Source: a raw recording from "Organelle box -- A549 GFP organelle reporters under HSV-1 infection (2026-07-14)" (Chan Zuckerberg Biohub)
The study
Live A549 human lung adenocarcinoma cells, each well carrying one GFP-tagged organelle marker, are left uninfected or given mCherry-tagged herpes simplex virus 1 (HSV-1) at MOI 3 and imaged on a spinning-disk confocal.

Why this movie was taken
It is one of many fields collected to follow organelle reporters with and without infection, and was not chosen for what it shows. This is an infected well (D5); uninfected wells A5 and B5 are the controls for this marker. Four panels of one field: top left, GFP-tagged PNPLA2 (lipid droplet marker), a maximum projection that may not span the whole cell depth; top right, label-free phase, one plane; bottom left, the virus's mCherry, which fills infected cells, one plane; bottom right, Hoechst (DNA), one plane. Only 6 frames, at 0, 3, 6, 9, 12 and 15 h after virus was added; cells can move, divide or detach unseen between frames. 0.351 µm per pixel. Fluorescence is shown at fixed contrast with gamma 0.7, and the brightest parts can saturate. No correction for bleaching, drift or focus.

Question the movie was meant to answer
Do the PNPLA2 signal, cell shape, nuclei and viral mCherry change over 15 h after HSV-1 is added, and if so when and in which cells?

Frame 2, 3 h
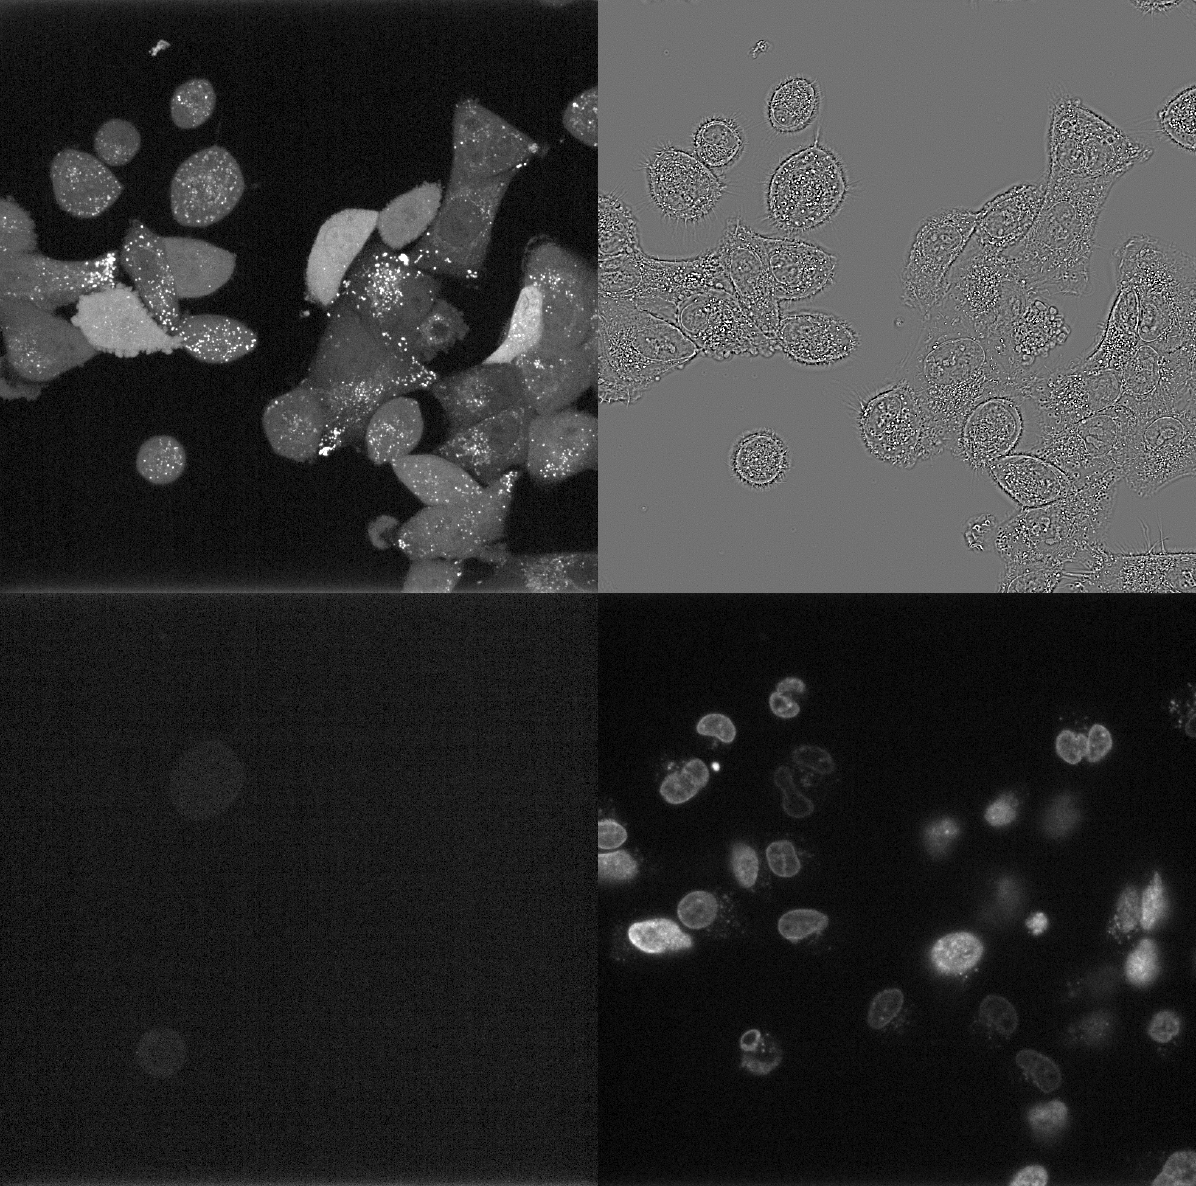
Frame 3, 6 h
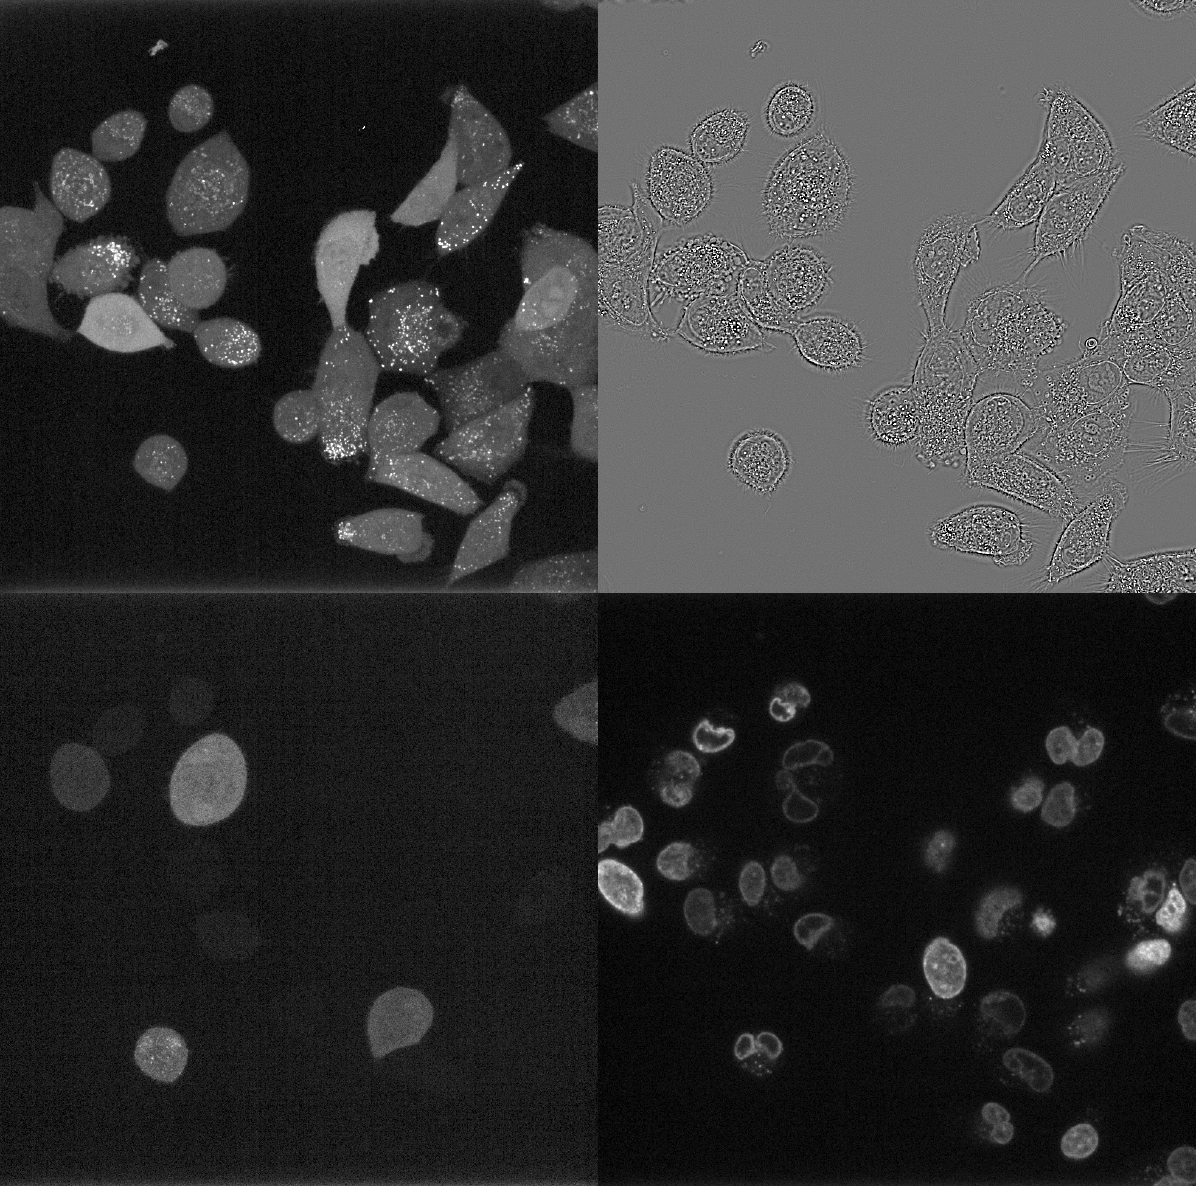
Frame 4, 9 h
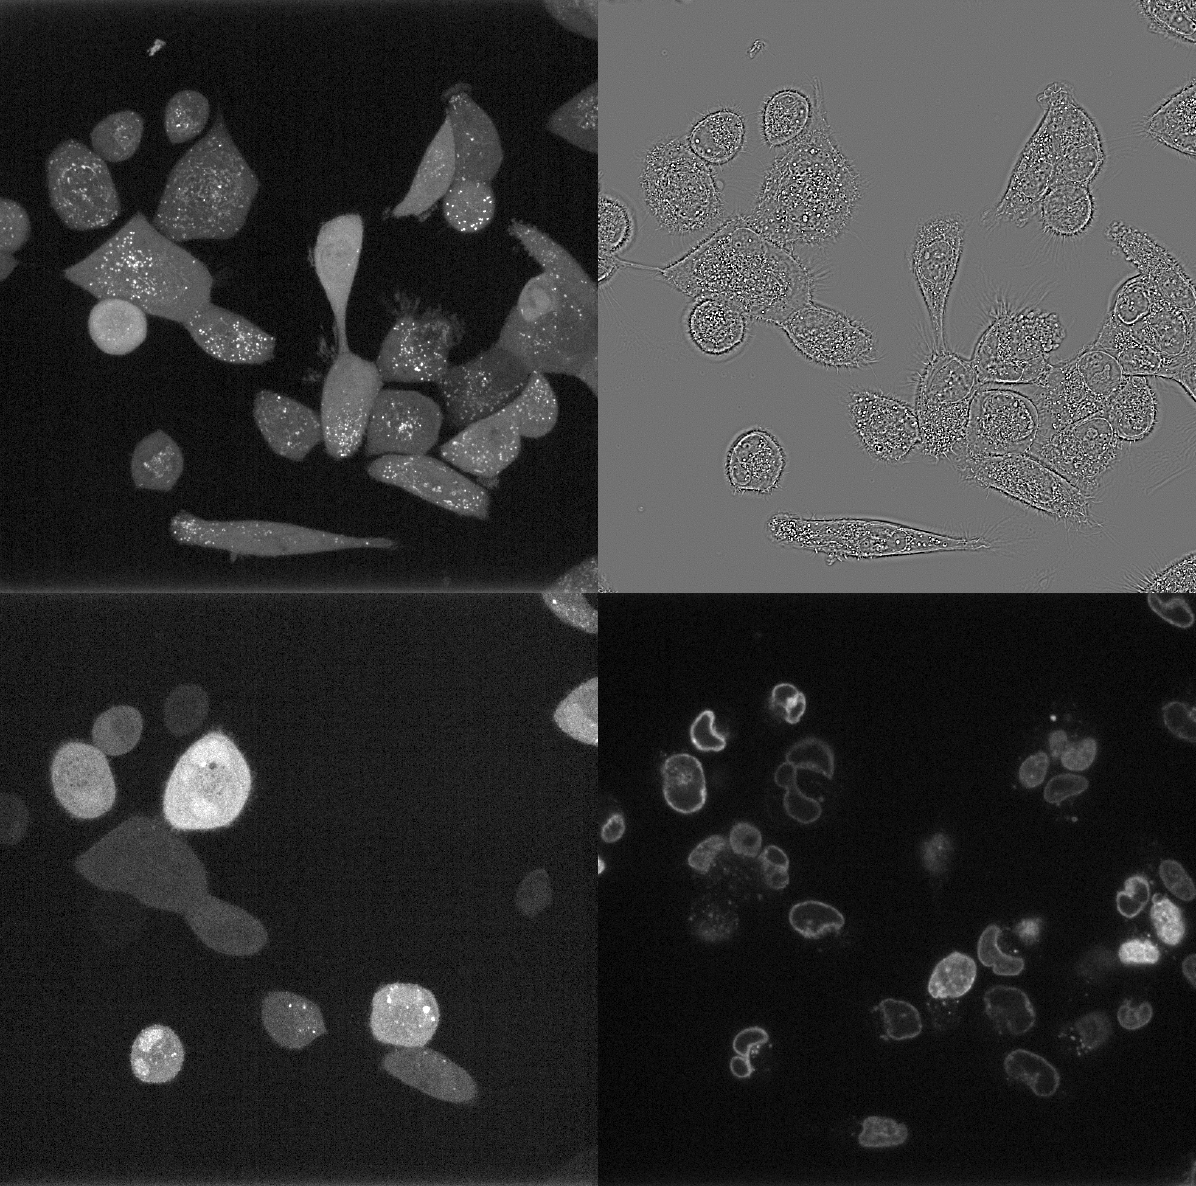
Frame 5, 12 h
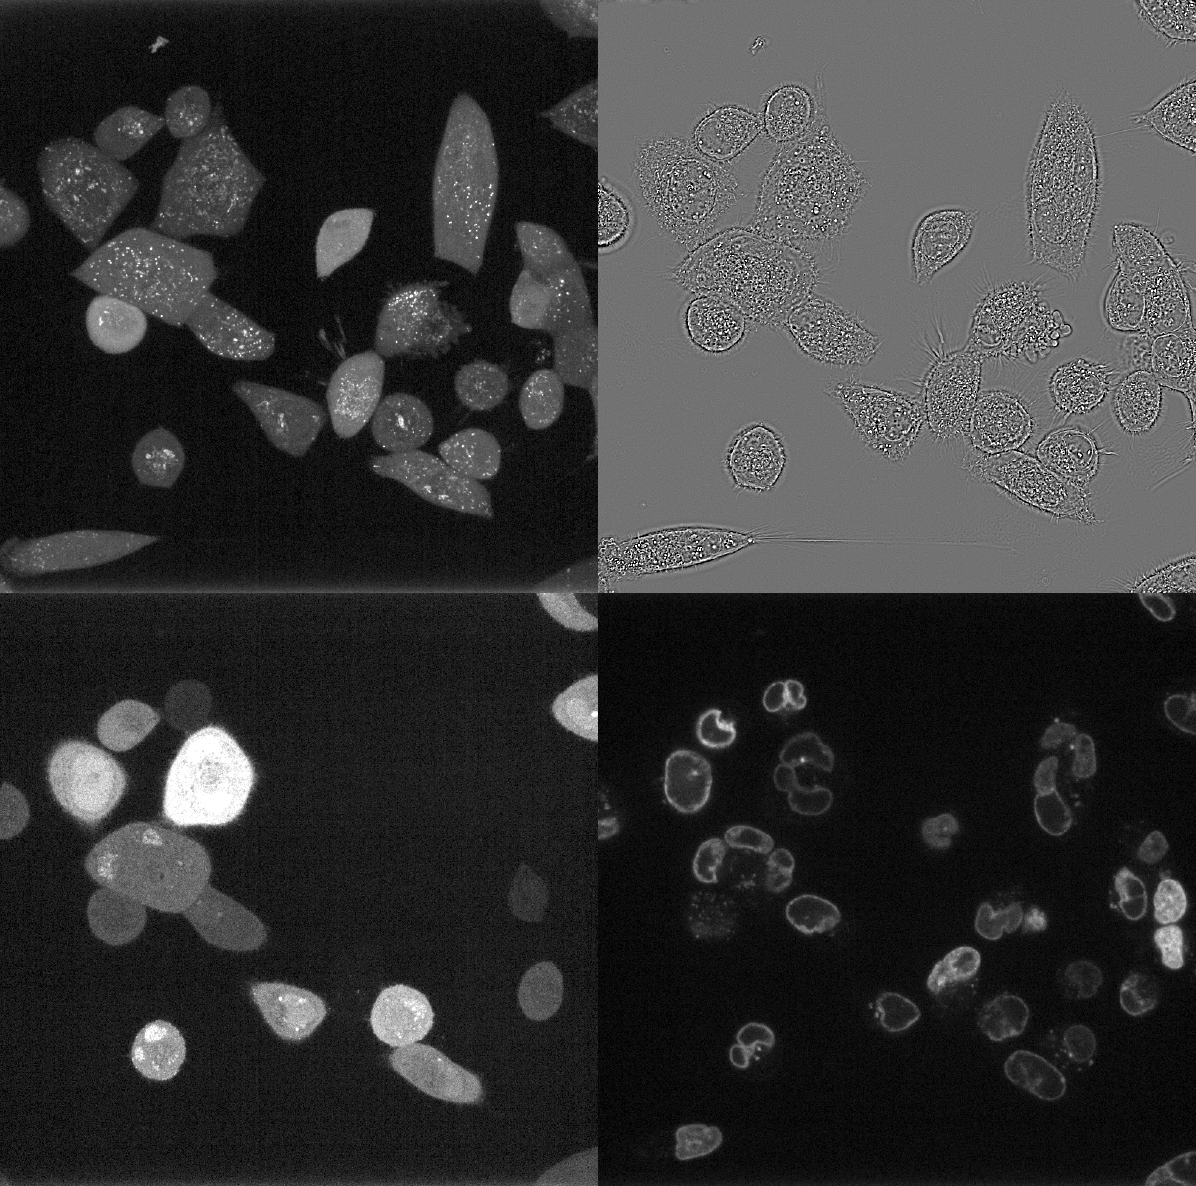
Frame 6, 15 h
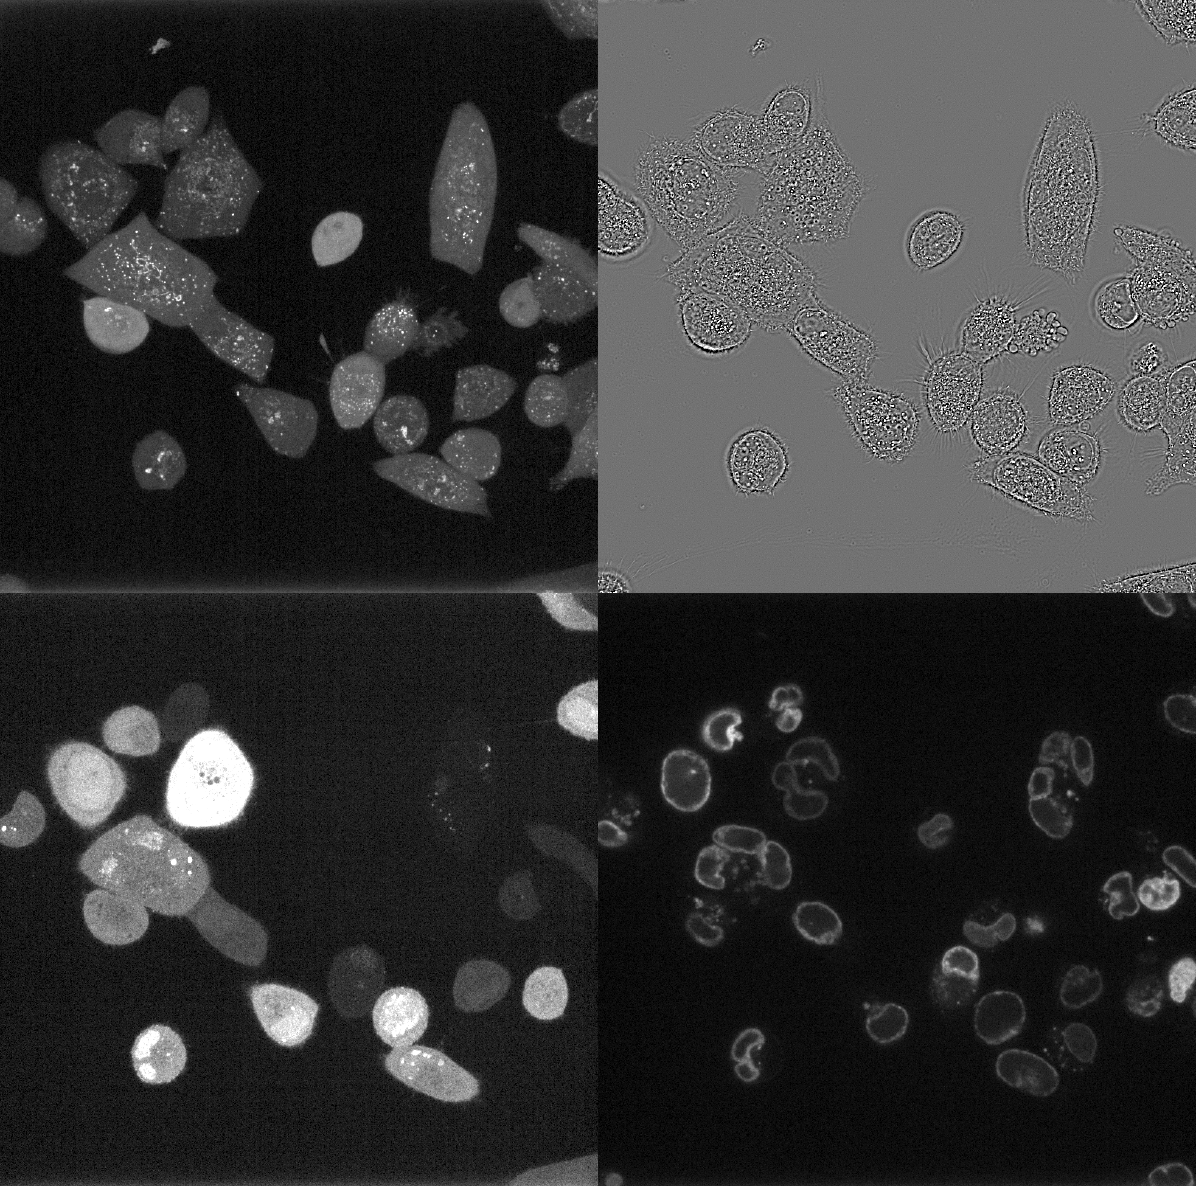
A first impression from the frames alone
Apparent cell merging occurs among cells with little or no mCherry, while touching cells with strong or unequal mCherry stay separate. Seen: by 9 h and 12 h two groups lose their internal borders and become smooth multinucleated bodies while mCherry is faint (left) or undetectable (spindle). The very bright large cell lies against the left body from about 9 to 15 h, yet a sharp step in mCherry remains between them. The rounded PNPLA2-bright neighbour also keeps its own PNPLA2 level while in contact. Known: HSV-1 entry and fusion need gD receptors, and gD expression can block receptor use. Inference: merging may have an early window that closes once cells are strongly infected. Alternatively, only certain neighbours, such as incompletely separated sisters, can merge. This selectivity is not explained by fusion simply rising with viral load. Only two groups were seen.

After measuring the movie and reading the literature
Herpes-infected cells merge before viral marker turns bright
In 3 of 4 herpes-infected fields, four small groups of separate lung cells appeared to merge while the virus's red marker was still at background in every partner, but once timing is allowed for, four events are too few to show that red cells have lost the ability to merge.

What the claim most needs is missing or did not support it. There is no membrane stain, fast imaging or fusion-deficient virus, so fusion, its cause and any receptor mechanism are inferred. A time-matched test of the selectivity was run and gives p = 0.23.

The merging itself is well supported. In the main movie three one-nucleus cells at 6 h become one three-nucleus body at 9 h; a binucleate cell and two neighbours, distinct at 9 h, become a four-nucleus spindle at 12 h. D5_12 and C5_3 each show one more group, between 6 and 9 h. In 4 of 4 groups a 1.3- to 2.0-fold PNPLA2-GFP difference between partners falls to 0.9- to 1.05-fold. This is not proof alone: disc placement matters, and one uninfected pair fell from 1.69 to 1.08 with its border still visible. GFP is a projection and could hide borders, but single-plane phase and mCherry also show none. Frames 3 h apart hide the act of merging.

Four events in 3 of 4 infected fields, and none noticed in 2 uninfected fields, make infection the likely cause (p = 0.04 on automated contact counts, events found by eye).

The second half, that red cells stay apart, is descriptively true but not established. All 11 measured partners were at background mCherry when last separate, and 0 of about 38 hand-listed contacts with a red partner visibly merged. But at 6 h, when three of four events begin, 95 of 117 contacts lack mCherry anyway. Within that start time, 3 of 95 versus 0 of 22 is no difference (p = 1.0); at 9 h, 1 of 43 versus 0 of 57 (p = 0.43). Pooling times gives 0.05-0.06, or 0.005 if linked junctions are counted as independent, which they are not.

Two neighbours speak against a simple mCherry rule. The tail cell was as faint as the left body (99 and 86 at 9 h) and the rounded cell almost negative (12), yet both stayed separate. The very bright cell may hardly touch the body: mCherry dips between them.

The proposed receptor loss is documented for virus entry: nectin-1 is gone from keratinocytes by 8 h (PMC10950026), although exclusion can begin by 2 h without new gD (PMC4810564). mCherry is a late marker; spindle nuclei look infected while it is near zero, so it may not report receptor state.

The nearest paper, PMC5962101, describes HSV-1 syncytia and mutants that prefer infected or uninfected partners. What is left as new is four live, reporter-timed events in A549 cells, and an untested idea.

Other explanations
1. Receptor-interference window (~15%). For: 0 of ~38 hand-listed mCherry-positive contacts merged; nectin-1 leaves keratinocyte surfaces by 8 h. Against: stratified p = 0.23; two faint or negative neighbours of the left body did not merge; positive-negative contacts, which a one-sided receptor model favours, did not merge either.
2. Particular partners or contacts required (~20%). For: low mCherry is not sufficient (tail, rounded neighbour). Against: no feature identified.
3. Incompletely separated sisters (~5%). For: the spindle includes a binucleate cell. Against: partners differ in GFP by 1.3-2.0-fold and have full separate outlines.
4. Overlap or close packing, no fusion (~10%). For: projected GFP, no membrane dye, 3 h gaps. Against: single-plane phase and mCherry lack borders.
5. One cell lost and another spread (~3%). Against: nuclear number conserved in left and spindle groups.
6. Fusion by input virions (~5%). Against: late timing (6-12 h). Not excluded.
7. Ordinary A549 fusion (~8%). Against: none noticed in two control fields; only 2 fields, by eye.

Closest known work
NEAREST: PMC5962101 (opened): cell fusion rarely occurs in HSV-1 infection; syncytia scored as 3 or more nuclei; gBsyn mutants prefer adjacent uninfected cells, gKsyn mutants and salubrinal-treated wild type prefer infected partners. Same: HSV-1 syncytia by 12 h, partner infection state matters. Differs: Vero cells, drug or mutants, fixed or bulk readout. Left as new: only four live events in A549 timed against a reporter.
PMC10950026 (opened): new gD clears nectin-1 (reduced by 2 h, gone by 8 h) and blocks superinfection; entry in keratinocytes, not cell fusion.
PMC4810564 (opened): superinfection exclusion by 2 h without new gD; entry only.
PMC1779275 (not opened; abstract): fusion from without by a syncytial strain.
PMC10892784 (not opened; abstract): hyperfusogenic gB.

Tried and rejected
Projection overlap as the full explanation: disfavoured, since single-plane phase and mCherry lack borders. Sisters: disfavoured. Very bright cell as a clean contact: downgraded. GFP equalisation as proof: rejected, because one control pair equalised with its border intact. Pooled test of selectivity: rejected as confounded by time; stratified p = 0.23. First background estimate failed and was redone. Script in a check stopped before its last summary; sums were completed in a check. No direct precedent found in searches.

